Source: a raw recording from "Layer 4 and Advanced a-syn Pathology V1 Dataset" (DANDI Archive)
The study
Alpha-synuclein preformed fibrils, which seed Lewy-like aggregates, were injected into mouse primary visual cortex (V1), and neuronal calcium was imaged there in vivo months later. The collection follows layer 4 activity at 3-6 months and, in other mice, an advanced stage of pathology.

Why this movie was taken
It is one of many recordings, a spontaneous activity run in live Scnn1a-Cre:GCaMP8s mouse 1085, 4 months after injection; whether this mouse got fibrils or was a control is not stated. Two-photon imaging of GCaMP8s, a calcium indicator mainly in layer 4 excitatory neurons; it brightens when they fire and does not label aggregates. Left: fluorescence, fixed contrast. Right: same field, dF/F above each pixel's 30th percentile in this clip, 0% (black) to +167% (white); fine speckle is noise, embossed edges are tissue motion. The clip is an excerpt (raw frames 2305-2904 of 3000, 10 Hz), 4 raw frames averaged per frame, 0.4 s apart, 0-59.6 s; brief events are blurred in time. Frames were rigidly aligned (shifts up to 4 px) and smoothed; bleaching is uncorrected. No scale; the view may be rotated or mirrored.

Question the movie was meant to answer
Without a labelled visual stimulus run, which cells change in fluorescence, when, and how are the changes distributed across the field and over time?

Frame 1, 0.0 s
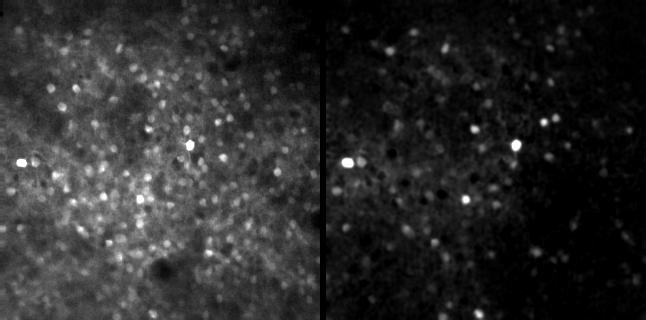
These are mainly layer 4 excitatory neurons of mouse V1, packed as small round somata in a diffuse glow of their own dendrites and axons, with dark gaps where blood vessels or unlabelled cells probably lie. In other work, layer 4 cells receive thalamic input, excite one another and pass activity mainly to layer 2/3, while local inhibition keeps firing sparse. Spikes open voltage-gated calcium channels; calcium binds GCaMP8s, which brightens quickly and dims more slowly as calcium is cleared. The run asks how this circuit behaves without a labelled visual stimulus, four months after injection. Fibrils can seed aggregates that disturb synapses and excitability, but this animal's treatment is unstated and aggregates are not labelled.

At this moment the network is sparsely active. A handful of scattered somata stand far above their own baselines, including one at the lateral edge of the field and one near its centre, while dozens are modestly raised and most sit near baseline. Neuropil is slightly elevated on one side, suggesting weak shared input there, and several soma-sized discs stay dark within it, probably cells not joining in. The brightest cells have probably just fired bursts, though sustained high calcium cannot be excluded from one frame.

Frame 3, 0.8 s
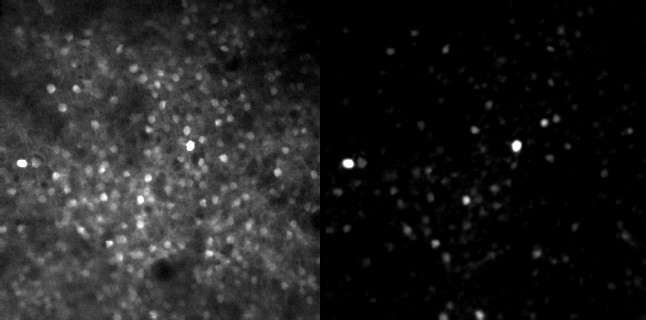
The shared activity is dying away while a few cells keep their calcium high. The raised neuropil falls to near baseline in two steps over 0.8 s, and many modestly raised somata dim with it. This fits the end of a weak population event: once input and firing drop, calcium is pumped out and GCaMP8s releases it within hundreds of milliseconds. Bleaching would be too slow to explain this, though a small shift in focal depth could contribute.

The soma at the lateral edge and the one near the centre stay at the display ceiling, while the lateral cell's immediate neighbour loses about half its signal. These two are probably still firing or clearing a very large calcium load, and saturation hides any partial decline. Other bright somata dim more gradually, so cells come down at different rates, but no neuron clearly starts firing during the fall. The soma-sized dark discs vanish as the surrounding neuropil reaches the display floor. That alone would hide them, so their loss does not tell us whether those cells had joined the shared rise.

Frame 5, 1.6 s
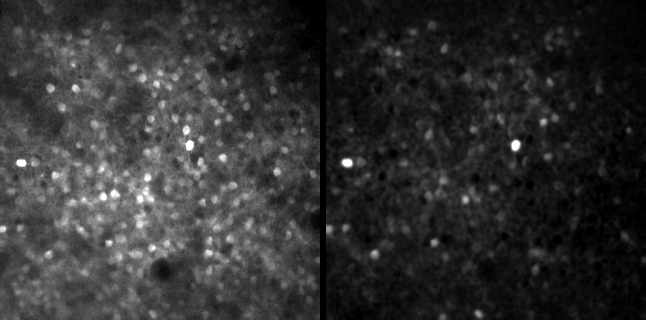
Layer 4 neuropil brightens abruptly across most of the field between 1.2 and 1.6 s, by roughly a fifth, but brain movement probably accounts for part of this. Shared synaptic input could raise calcium in many dendrites and axons at once. However, curved edges appear around some cells, a sign of displacement. Several somata look bright in raw fluorescence yet are little above their own baselines, so they are bright at rest, from more indicator or steady calcium, rather than newly active. The dark discs that reappear could be cells not joining the rise or cells that left the focal plane.

The lateral and central somata stay at the display ceiling through this change, favouring sustained high calcium from continued firing or slow clearance. A soma on the lateral side, well away from the first, jumps from near baseline to about half the ceiling, far more than the neuropil around it, and is the best candidate for new firing. Some previously bright cells dim, so activity is probably changing hands among neurons beneath the movement.

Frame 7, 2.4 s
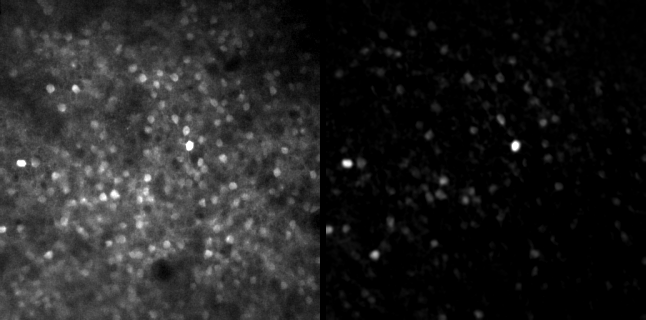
The layer 4 population settles back toward baseline over 0.8 s, leaving a sparse set of active cells. Neuropil dims in two steps, first on the side opposite the lateral bright soma and then nearly everywhere. Calcium clearance after shared input ends would fit this, but the curved edges and dark discs fade too, so tissue returning to its usual focal plane probably contributes.

Individual neurons do not simply follow that fall. A small cluster of somata between the lateral and central bright cells gains calcium by 2.0 s while the surrounding neuropil dims, and its brightest member has only partly faded by 2.4 s, suggesting brief local firing. The likely newly firing lateral soma stays raised, whereas some other cells dim quickly.

The two brightest somata remain at the ceiling. Repeated spiking is the likeliest cause, since calcium from one brief burst should usually clear sooner; permanent overload is unlikely because each must be far dimmer for much of the clip.

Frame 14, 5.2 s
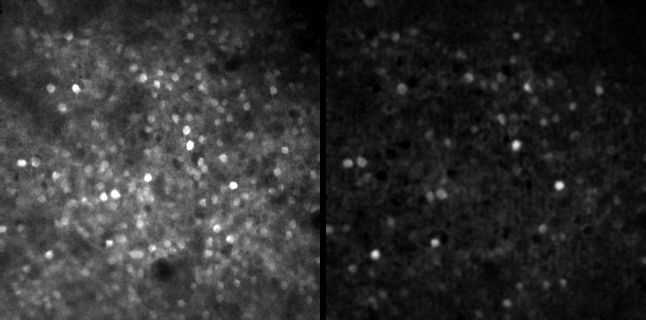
Activity passes gradually between individual layer 4 neurons as the two cells that dominated so far come down. The lateral-edge soma falls from the display ceiling to about half of it by 5.2 s, and the central soma follows later, dimming mainly after 4.0 s. In other work GCaMP8s decays within about a second after a brief burst, so these slow falls probably reflect firing that tapers off, though slow clearance of a large calcium load remains possible.

Meanwhile, a soma beyond the central cell, barely raised at 2.4 s, jumps to more than half the ceiling by 3.2 s and then creeps up to rival the central cell by 5.2 s. An initial burst followed by continued spiking would give this fast onset and long hold. A second soma, nearer the large dark gap, rises from about 4.0 s, and the lateral cell's neighbour brightens as that cell fades. Nothing here shows that one cell drives another.

Neuropil flickers with tissue movement, but at 5.2 s it lifts evenly, without strong edges, leaving dark discs. Weak shared input is plausible, though a focus shift could look the same.

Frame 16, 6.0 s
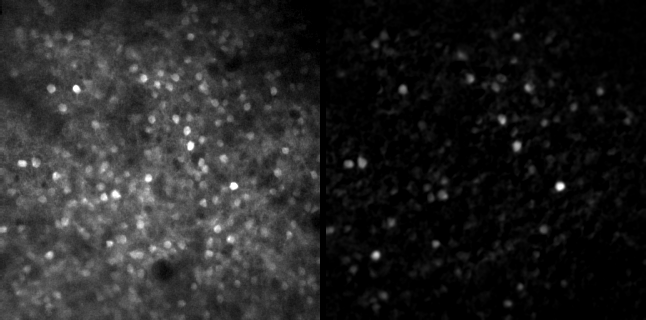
The weak shared lift in layer 4 neuropil subsides, and individual neurons then go different ways. Neuropil falls evenly by 5.6 s and is close to baseline by 6.0 s, as expected if brief synaptic input ended and calcium was cleared from dendrites and axons. The dark discs fade with it. Movement-like streaks at 6.0 s mean a focus change probably adds to the late fall.

The soma beyond the central cell strengthens to its highest level so far, near the display ceiling, while its surroundings dim, so it is still firing and probably faster. The central soma declines modestly, and the soma nearer the large dark gap loses about half its signal in 0.8 s, more like clearance after a short burst. A cell in the short row close to the central soma holds its calcium level through the neuropil fall, which suggests that its modest signal is its own and not the surrounding shared lift.

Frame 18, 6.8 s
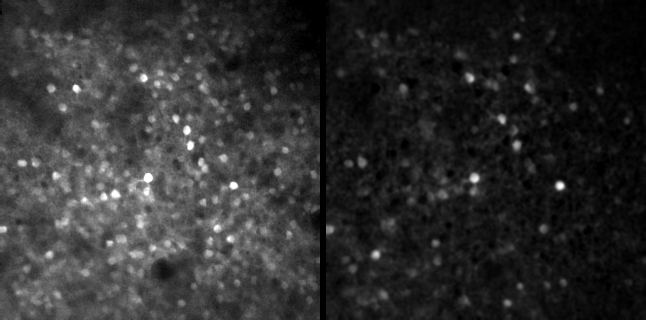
A layer 4 neuron fires abruptly while weak activity spreads through the surrounding neuropil. The soma lies between the earlier small cluster and the central soma. It is near its own baseline at 6.0 and 6.4 s, then comes close to the display ceiling by 6.8 s. It was already visible in focus, so movement is unlikely to explain the jump; a dense burst probably opened many calcium channels within one 0.4 s frame, a steeper onset than in the soma beyond the central cell, which took about 0.8 s to rise. A smaller soma touching it also rises, from shared input or, partly, from its neighbour's blurred light.

Neuropil lifts slightly at 6.4 s and more at 6.8 s, fairly evenly and with few edges, and dark discs return. Shared synaptic input fits, with those cells not joining, though a focus shift could mimic it.

The soma beyond the central cell stays near the ceiling, so its firing probably continues, while the lateral pair keeps fading slowly.

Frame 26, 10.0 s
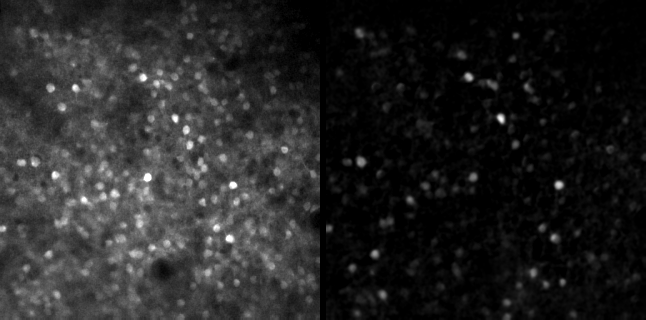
Activity keeps passing between single layer 4 neurons, on different time courses, while the shared lift dies away. The abruptly firing soma stays very bright at 7.2 s, then falls in stages to an intermediate level by 10.0 s. That is slow for one short burst, so its firing probably tapered off, though a large calcium load could also clear slowly. The smaller soma touching it has nearly faded by 8.4 s while the larger cell is still bright, so blurred light from its neighbour cannot explain its whole rise.

In the short row of neurons near the field centre, one modestly raised soma reaches the display ceiling by about 8.4 s and stays very bright, suggesting sustained spiking. The larger lateral-pair soma also recovers by 8.8 s, so its slow fade was not a one-way decline. Other cells rise at scattered sites, including one near the large dark gap by 9.6 s.

Neuropil flickers with movement, then nears baseline by 10.0 s. These cells stay active without it, favouring cell-specific firing over a common wave.

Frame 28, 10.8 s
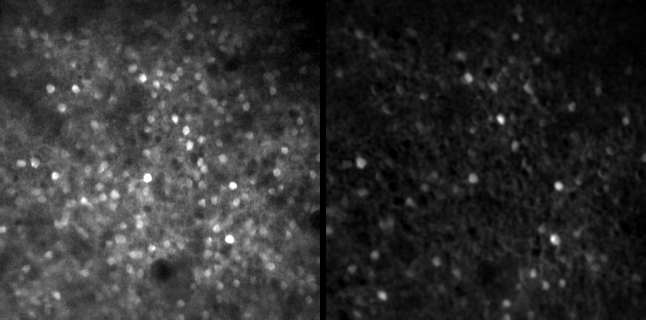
Several widely separated layer 4 neurons fire almost together after a short quiet spell. Neuropil is close to baseline by 10.4 s, yet the brightest soma in the short row near the field centre stays very bright, though below its peak, and the larger lateral-pair soma stays well raised. This favours continued spiking in those cells, with little shared rise to support it.

By 10.8 s neuropil brightens nearly everywhere with embossed cell edges, so displacement contributes. Individual somata rise far beyond it. On the side opposite the lateral pair, an already active soma jumps from about 30% to 80% of the display ceiling. The neuron that fired abruptly at 6.8 s regains about half the ceiling, and two cells on the far side of the field near the large dark gap also step up. These gains are three to six times the neuropil's, so new spikes are likely, and a common input to a subset is plausible, though coincidence is possible. A lateral soma between the pair and the dark gap had already dimmed by 10.4 s, as expected of clearance after its firing slowed.

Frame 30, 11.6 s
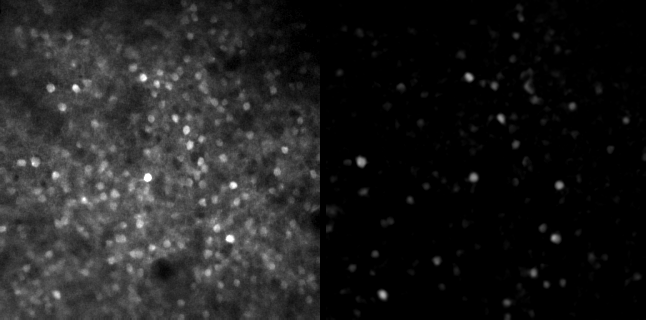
The shared lift in layer 4 ends abruptly, leaving scattered neurons with high calcium. Neuropil stays raised at 11.2 s even though most embossed edges have faded, which favours brief shared input over displacement. It then falls to or below baseline almost everywhere by 11.6 s. Calcium clearance after the input stopped is plausible, but resting somata and most active somata lose a similar share of their light, about 15%, so a change in focal depth or in light reaching the whole field could also contribute.

Individual cells diverge before that fall. The brightest soma in the short row dims clearly by 11.2 s while its surroundings are still raised, so its firing has probably slowed. Over the same 0.4 s, the soma between that row and the large dark gap gains further, as does one near the field margin on the gap's side, suggesting that their spiking outlasted the common onset. Both have lost much of that gain by 11.6 s, but in the same step as the shared fall, so their own decline cannot be separated from it.

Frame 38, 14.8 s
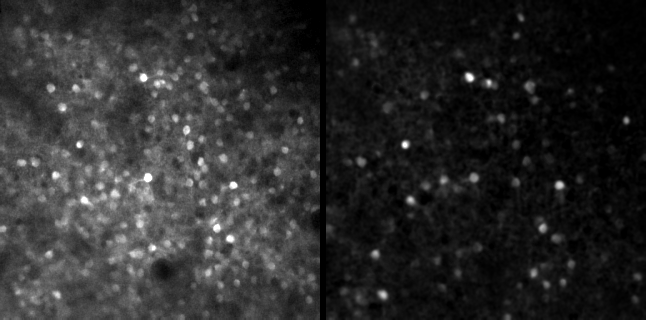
Several layer 4 neurons begin or resume firing almost together, after a quiet spell in which others wound down. Neuropil stays at or below baseline at 12.0 s, then rises weakly with a mottled texture by 13.2 s, so slight displacement could contribute to that lift.

Between the lateral pair and the field centre, a nearly silent soma is faintly raised at 13.6 s, clearer at 14.4 s and at the display ceiling by 14.8 s. A few spikes followed by a dense burst would fit this acceleration. In the same last 0.4 s, scattered somata rise, including a bright cell near the field centre that had faded to near baseline. Neuropil barely changes over that step, so shared blur or focus is an unlikely full explanation. Common input to a subset is possible, but coincidence is too.

Other cells keep their own timing: one soma swells and fades over about 2 s, while the larger lateral-pair cell dims, probably as its firing slows.

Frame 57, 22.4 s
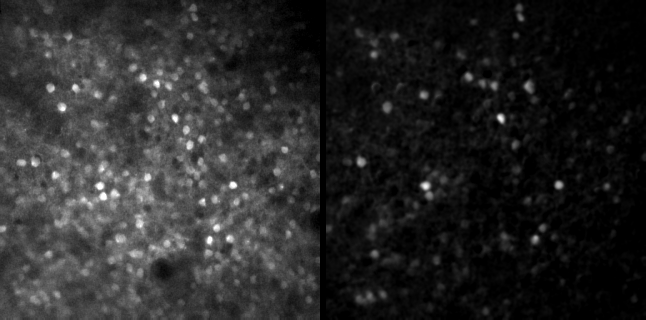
Layer 4 neurons keep very different time courses, but some of them step up together. The soma that reached the display ceiling at 14.8 s is dim by 16.0 s and near baseline by 17.2 s, supporting one short, dense burst followed by calcium clearance. A neuron in the short row near the field centre instead hovers around half the ceiling for several seconds, then climbs to it between 19.6 and 21.2 s, probably as faster spiking adds calcium. Another bright soma dips near 17.6 s, regains its peak at 19.2 s and fades after 20.4 s, so its long signal is at least two bouts.

Neuropil lifts broadly at 18.4 s, leaving dark discs. Over 18.0 to 18.8 s, that soma and two others far from it on the opposite side rise well beyond the lift; all three had also risen near 14.8 to 15.2 s. Repeated common input to a subset would explain this. The row neuron does not surge with it, so recruitment is selective.

In a small cluster between the lateral pair and the field centre, a modestly active cell more than doubles its signal between 21.2 and 22.4 s, probably a new burst. A touching soma brightens slightly, perhaps partly from blurred light.

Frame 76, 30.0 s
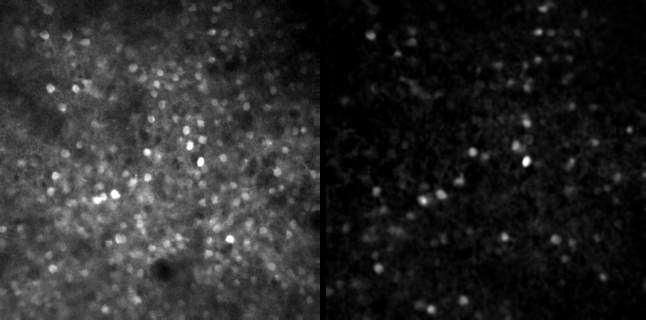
Layer 4 exchanges most of its active neurons within about 2 s. The cells that carried activity until 26.0 s fade together from 26.4 to 28.0 s, and a largely different, widely scattered set rises by 28.8 s. Smeared somata and curved edges at 26.4 s mark brain movement at the start of the exchange. A small focus shift may contribute, but most resting somata keep their contrast and the silenced cells remain visible, so a change in firing is the likelier main cause. The mouse may have moved and altered the drive to the circuit, but behaviour is not recorded. In layer 2/3 of mouse V1, groups of neurons are also coactive without stimuli [PMC8376248].

Within the exchange, a soma near the field centre climbs from near baseline at 26.4 s to the ceiling by 27.6 s, with thin processes, probably dendrites, radiating from it. Back-propagating spikes would explain this, though local input could add. The processes are lost by about 29.2 s while the soma stays bright, but weak signal sinks into noise sooner. The central soma of the opening seconds fires again, and a neuron beyond it nears the ceiling by 29.6 s.

Earlier, the clustered cell bright at 22.4 s stays at about half the ceiling until 26.4 s, so it kept firing, and a distant soma is very bright from 24.8 to 26.0 s.

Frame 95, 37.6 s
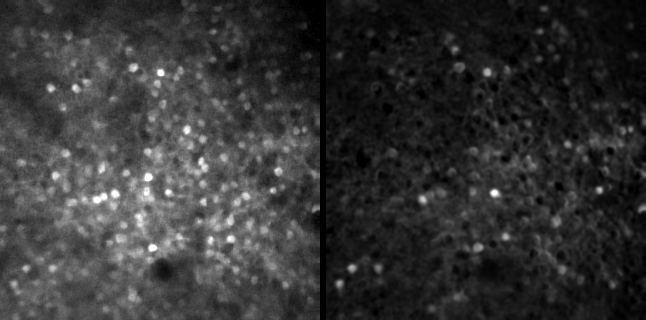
A scattered set of layer 4 neurons stays active for about 8 s, then gives way to another set. The neuron beyond the central cell that neared the ceiling at 29.6 s stays very bright at 31.2 s, then dims by 33.6 s. A soma close to it gains from about 31 s, jumps at 33.2 s, stays bright to 35.2 s and has fallen by half at 36.4 s. A connection between them is possible, but the overlap does not show it.

Several widely separated somata near the field margins stay very bright from about 31.2 to 35.2 s and come down over the next 1 to 2 s, with little neuropil change. Sustained firing that ends with a shared drop in drive is plausible, but ring-like outlines at 36.4 s suggest focus contributes.

At 36.8 s neuropil brightens broadly with embossed edges, and about ten scattered somata, most of them near baseline at 36.4 s, rise well above it in the same 0.4 s. Common input to a new subset would explain this; movement adds uncertainty to the smaller rises. One soma near the field centre continues in steps to near the ceiling by 37.6 s, when neuropil lifts again with crescent edges and dark discs. Its steady climb over about 1.2 s suggests repeated spikes adding calcium.

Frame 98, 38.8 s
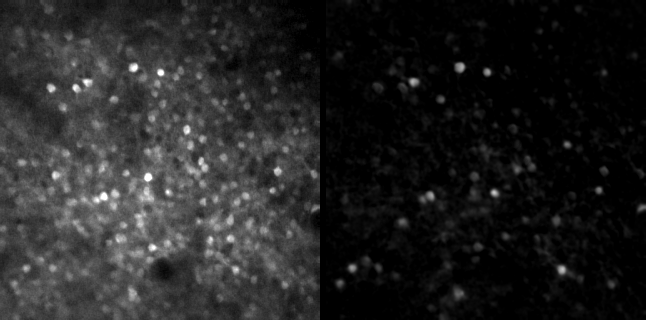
Several layer 4 neurons gain calcium while the field-wide lift fades, so their firing is not simply following the neuropil. In a loose group on the far side of the field from the large dark gap, one soma is only slightly raised at 38.0 s, reaches about half the ceiling at 38.4 s and holds it at 38.8 s, probably from a new burst. A larger soma nearby, already climbing, steps up in the same 0.4 s, so the two may share input. Beyond the dark gap, another cell builds from modest levels to more than half the ceiling by 38.8 s, more like repeated spikes adding calcium. A thin line beside it could be a dendrite, but it was already visible before the soma's rise.

The soma that neared the ceiling at 37.6 s comes down only gradually, so its firing has probably slowed, or a large calcium load is clearing.

Crescent edges and dark discs weaken by 38.0 s, but neuropil stays somewhat raised before nearing baseline at 38.8 s. Movement may therefore not explain the whole lift; fading shared input is plausible, though a slow focus shift could look similar.

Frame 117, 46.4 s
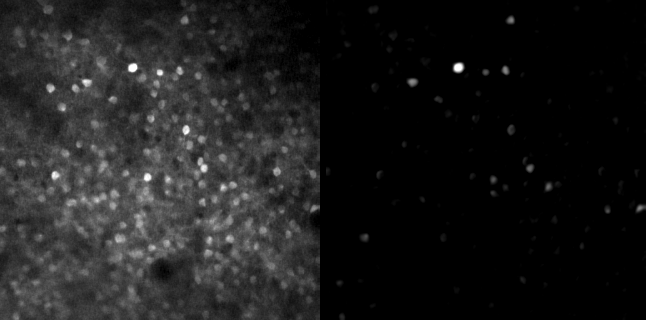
Layer 4 activity narrows from a scattered burst of firing to a few persistently active neurons. Between 38.8 and 40.0 s several widely separated somata brighten well beyond a weak neuropil lift, some going from near baseline to most of the way to the ceiling within 0.4 s, so a subset probably fired together. Most are much dimmer by 41.2 s as the neuropil falls to or below baseline, fitting brief bursts followed by calcium clearance. The cell beyond the dark gap is already fading by 40.0 s.

The larger soma in the far group reaches the display ceiling by 40.0 s and stays there through 46.4 s. Lasting more than 6 s through quiet neuropil, this probably needs continued spiking, although saturation hides any partial decline.

Two other somata on that side climb from about 42.4 s and peak at 44.8 s, in the same frame as a third soma nearer the field centre. All three then dim, with only a slight neuropil rise at the peak. A cell beside one of them barely changes, so focus alone is unlikely and shared input to a few cells is plausible. The third soma touches a neighbour that stays dim throughout, showing separate firing despite their contact.

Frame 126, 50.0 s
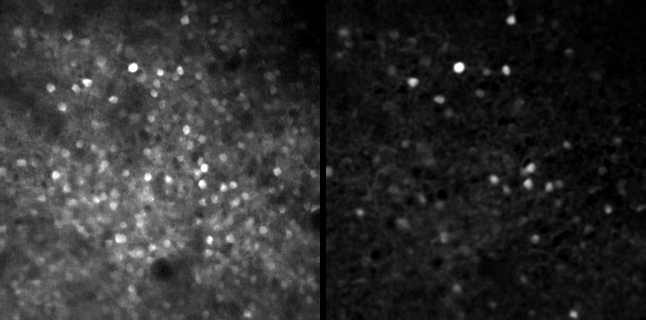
Layer 4 recruits a scattered set of neurons together, and their signals then rise and fall in step. By 47.2 s neuropil lifts weakly while many separated somata rise much further, about eighteen of the sites followed and none of them falling, so common input to a subset is likely. A cell near the persistent soma and one at the edge of the central group come close to the ceiling.

At 48.8 s nearly all of these cells dip at once, and by 49.6 s many recover, which fits a shared drive that pauses and returns. However, neuropil, resting somata and active somata all lose about 15% of their light at the dip, so a change in focus or in light reaching the whole field could also produce it. Within the central group, a nearly silent soma builds to very bright by 49.6 s, with the dip in between, and its neighbours rise with it. Shared local drive is possible, but connections are not shown.

The persistent soma remains at the ceiling after about 10 s, probably still spiking. At 50.0 s neuropil brightens broadly with dark discs and fine edges, yet these somata do not surge, so displacement probably contributes.

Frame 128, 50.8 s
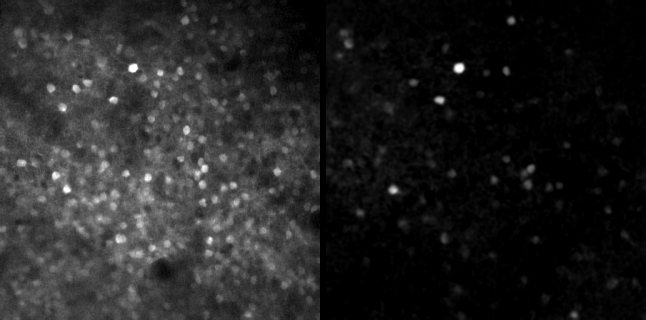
Layer 4 activity drains from the central group and appears in a few separate neurons as the field-wide lift ends. Neuropil drops mostly by 50.4 s, along with its fine edges and dark discs. The central group loses about a third of its signal or more in that same step, so displacement or a field-wide dimming may contribute. It keeps fading by 50.8 s, when neuropil barely changes, and this second fall is better explained by slowed firing and calcium clearance.

Meanwhile, a soma far to one side of the central group, barely above its surroundings at 50.0 s, is clearly raised at 50.4 s and much brighter by 50.8 s. Rising against the falling neuropil, it has probably fired a new burst. Neuropil around it stays slightly more raised than around the central group or on the opposite side, so weak local input there is possible, though a nearby cell that is bright in raw fluorescence stays near its own baseline.

Near the persistent soma, which is still at the ceiling, one cell brightens by 50.4 s and holds while another fades over the same two frames, so neighbours again keep separate timing.

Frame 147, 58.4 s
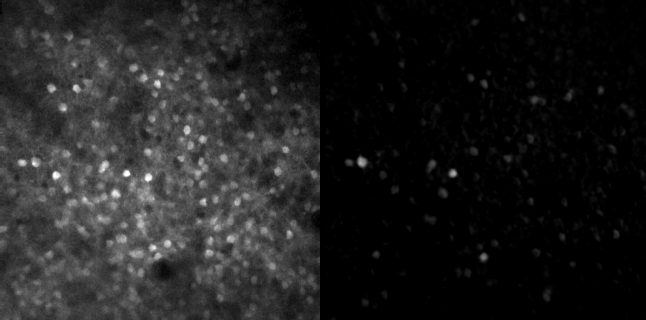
Layer 4 falls quiet as the whole active set winds down, and only a few other cells take over. From 50.8 to 52.0 s the central group and the far group fade together to low levels. The long-active neuron leaves the display ceiling in the same interval, is intermediate by 52.0 s, faint by 54.4 s and near baseline by 58.4 s, though still visible in focus. It barely responds to a weak, even neuropil lift at 53.2 s, so spiking probably tapered off as calcium was cleared. A drop in drive common to these cells is likely, since resting somata keep their contrast. The soma that burst at 50.8 s is mostly back down by 53.2 s, as expected of a shorter event.

The lateral-edge pair from the opening seconds becomes active again. The cell that began the clip at the ceiling is moderately raised from 53.2 to 57.6 s, while its neighbour strengthens from about 56.4 s, jumps at 57.6 s and is much brighter by 58.4 s as the first fades. The sequence does not show a connection. Another neuron, toward the field centre, jumps at 57.6 s and peaks at 58.0 s, probably in a new burst, and stays high after a brief neuropil lift has ended. Fine edges at 54.4 and 58.4 s make the weakest changes uncertain.

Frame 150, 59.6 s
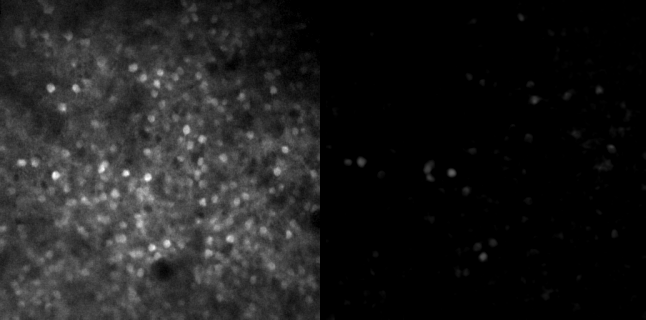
Layer 4 ends the clip sparsely active, with recent bursts winding down as a small local group gains calcium. The brighter soma of the lateral-edge pair falls by more than half from 58.4 to 59.6 s, while its neighbour stays weakly raised. The neuron toward the field centre that peaked at 58.0 s dims somewhat more slowly, so slowing spikes or a lingering calcium load are likely.

Between these cells, both members of a touching pair, which had faded by 58.8 s, brighten modestly together at 59.2 s and stay raised at 59.6 s. Neuropil is then at or below baseline and the fine edges have gone, so new firing is more likely than displacement. Near the large dark gap, the brighter soma declines, and any weak rise in its small neighbours comes too late in the clip to judge.

Across the minute, activity has been carried by successive scattered sets of neurons that largely replaced one another near 27, 37 and 51 s, with individual time courses within each set and weaker, movement-mixed shared lifts. With treatment unstated, this pattern cannot be attributed to fibrils.

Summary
Layer 4 excitatory neurons receive thalamic and local input; when they spike, calcium enters and GCaMP8s brightens, then dims as calcium is cleared. Throughout the minute a sparse set of neurons carried most of the activity, and that set was largely replaced near 27, 37 and 51 s.

Two cells dominated the first seconds and came down mainly between 2.4 and 5.2 s. Others then took over with different dynamics. One fired abruptly at 6.8 s, another surged at 14.8 s and was near baseline by 17.2 s, and a third hovered at half the display ceiling before climbing to it from 19.6 to 21.2 s. From 26.4 to 28.0 s most of these cells fell, and a new scattered set was active by 28.8 s, including a soma whose burst at 27.6 s came with signal in thin processes. That set faded near 36 s and another followed. One of its neurons held very high calcium from about 40 to 51 s. It wound down along with the rest of its set, after which only a few cells were active, including the lateral-edge pair seen at the start.

Weak field-wide neuropil lifts recurred, for example near 1.6, 10.8, 36.8 to 37.6 and 50.0 s, but brain movement contributed to many.

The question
The movie answers this partly. Scattered somata across the field change strongly, for roughly one second to more than 10 s, with no evident travelling wave or fixed active zone. Activity is not simply independent from cell to cell. Of about 15 sites clearly active just before 26 s, only one was among the roughly 21 active from 28.8 to 32 s. Separated cells also rise together, at 10.8, 14.8, 36.8, 39.2 and 47.2 s, suggesting common input to subsets, though coincidence remains possible for the smaller events.

Shared neuropil changes are less certain because edges and dark discs at 1.6, 10.8 and 37.6 s indicate movement or focus shifts, and some abrupt falls, as at 11.6 and 48.8 s, dim all structures alike. Spike counts, connections, behavioural state and any fibril effect cannot be determined here.

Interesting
1. The active set turns over in about 2 s near 27 s, with movement at the start, and again near 37 and 51 s. Most resting somata keep their contrast, so a change in firing is likelier than loss of focus, with moderate confidence; a small depth shift could add. Another spontaneous clip from this mouse shows similar switches, some near movement. Recording running, whisking and pupil size, with a second, calcium-insensitive label to follow depth, would separate behaviour from focus.

2. One neuron stayed at the display ceiling for about 11 s (40 to 51 s), then recovered. Prolonged spiking is likelier than slow calcium clearance, with moderate confidence. Targeted electrical recording during imaging would separate them. In other work, striatal fibril injection raised spontaneous activity and synchrony in layer 2/3 of somatosensory cortex nine months later [PMC8643497], but treatment is unstated here; comparing fibril and control mice, with aggregates labelled afterwards, would test a link.

3. Many somata are bright in raw fluorescence yet close to their own baselines throughout. They may express more indicator or hold tonically high calcium, which this baseline would hide. Confidence is high in the mismatch and low in its cause. A calcium-insensitive co-label or lifetime imaging would distinguish these.

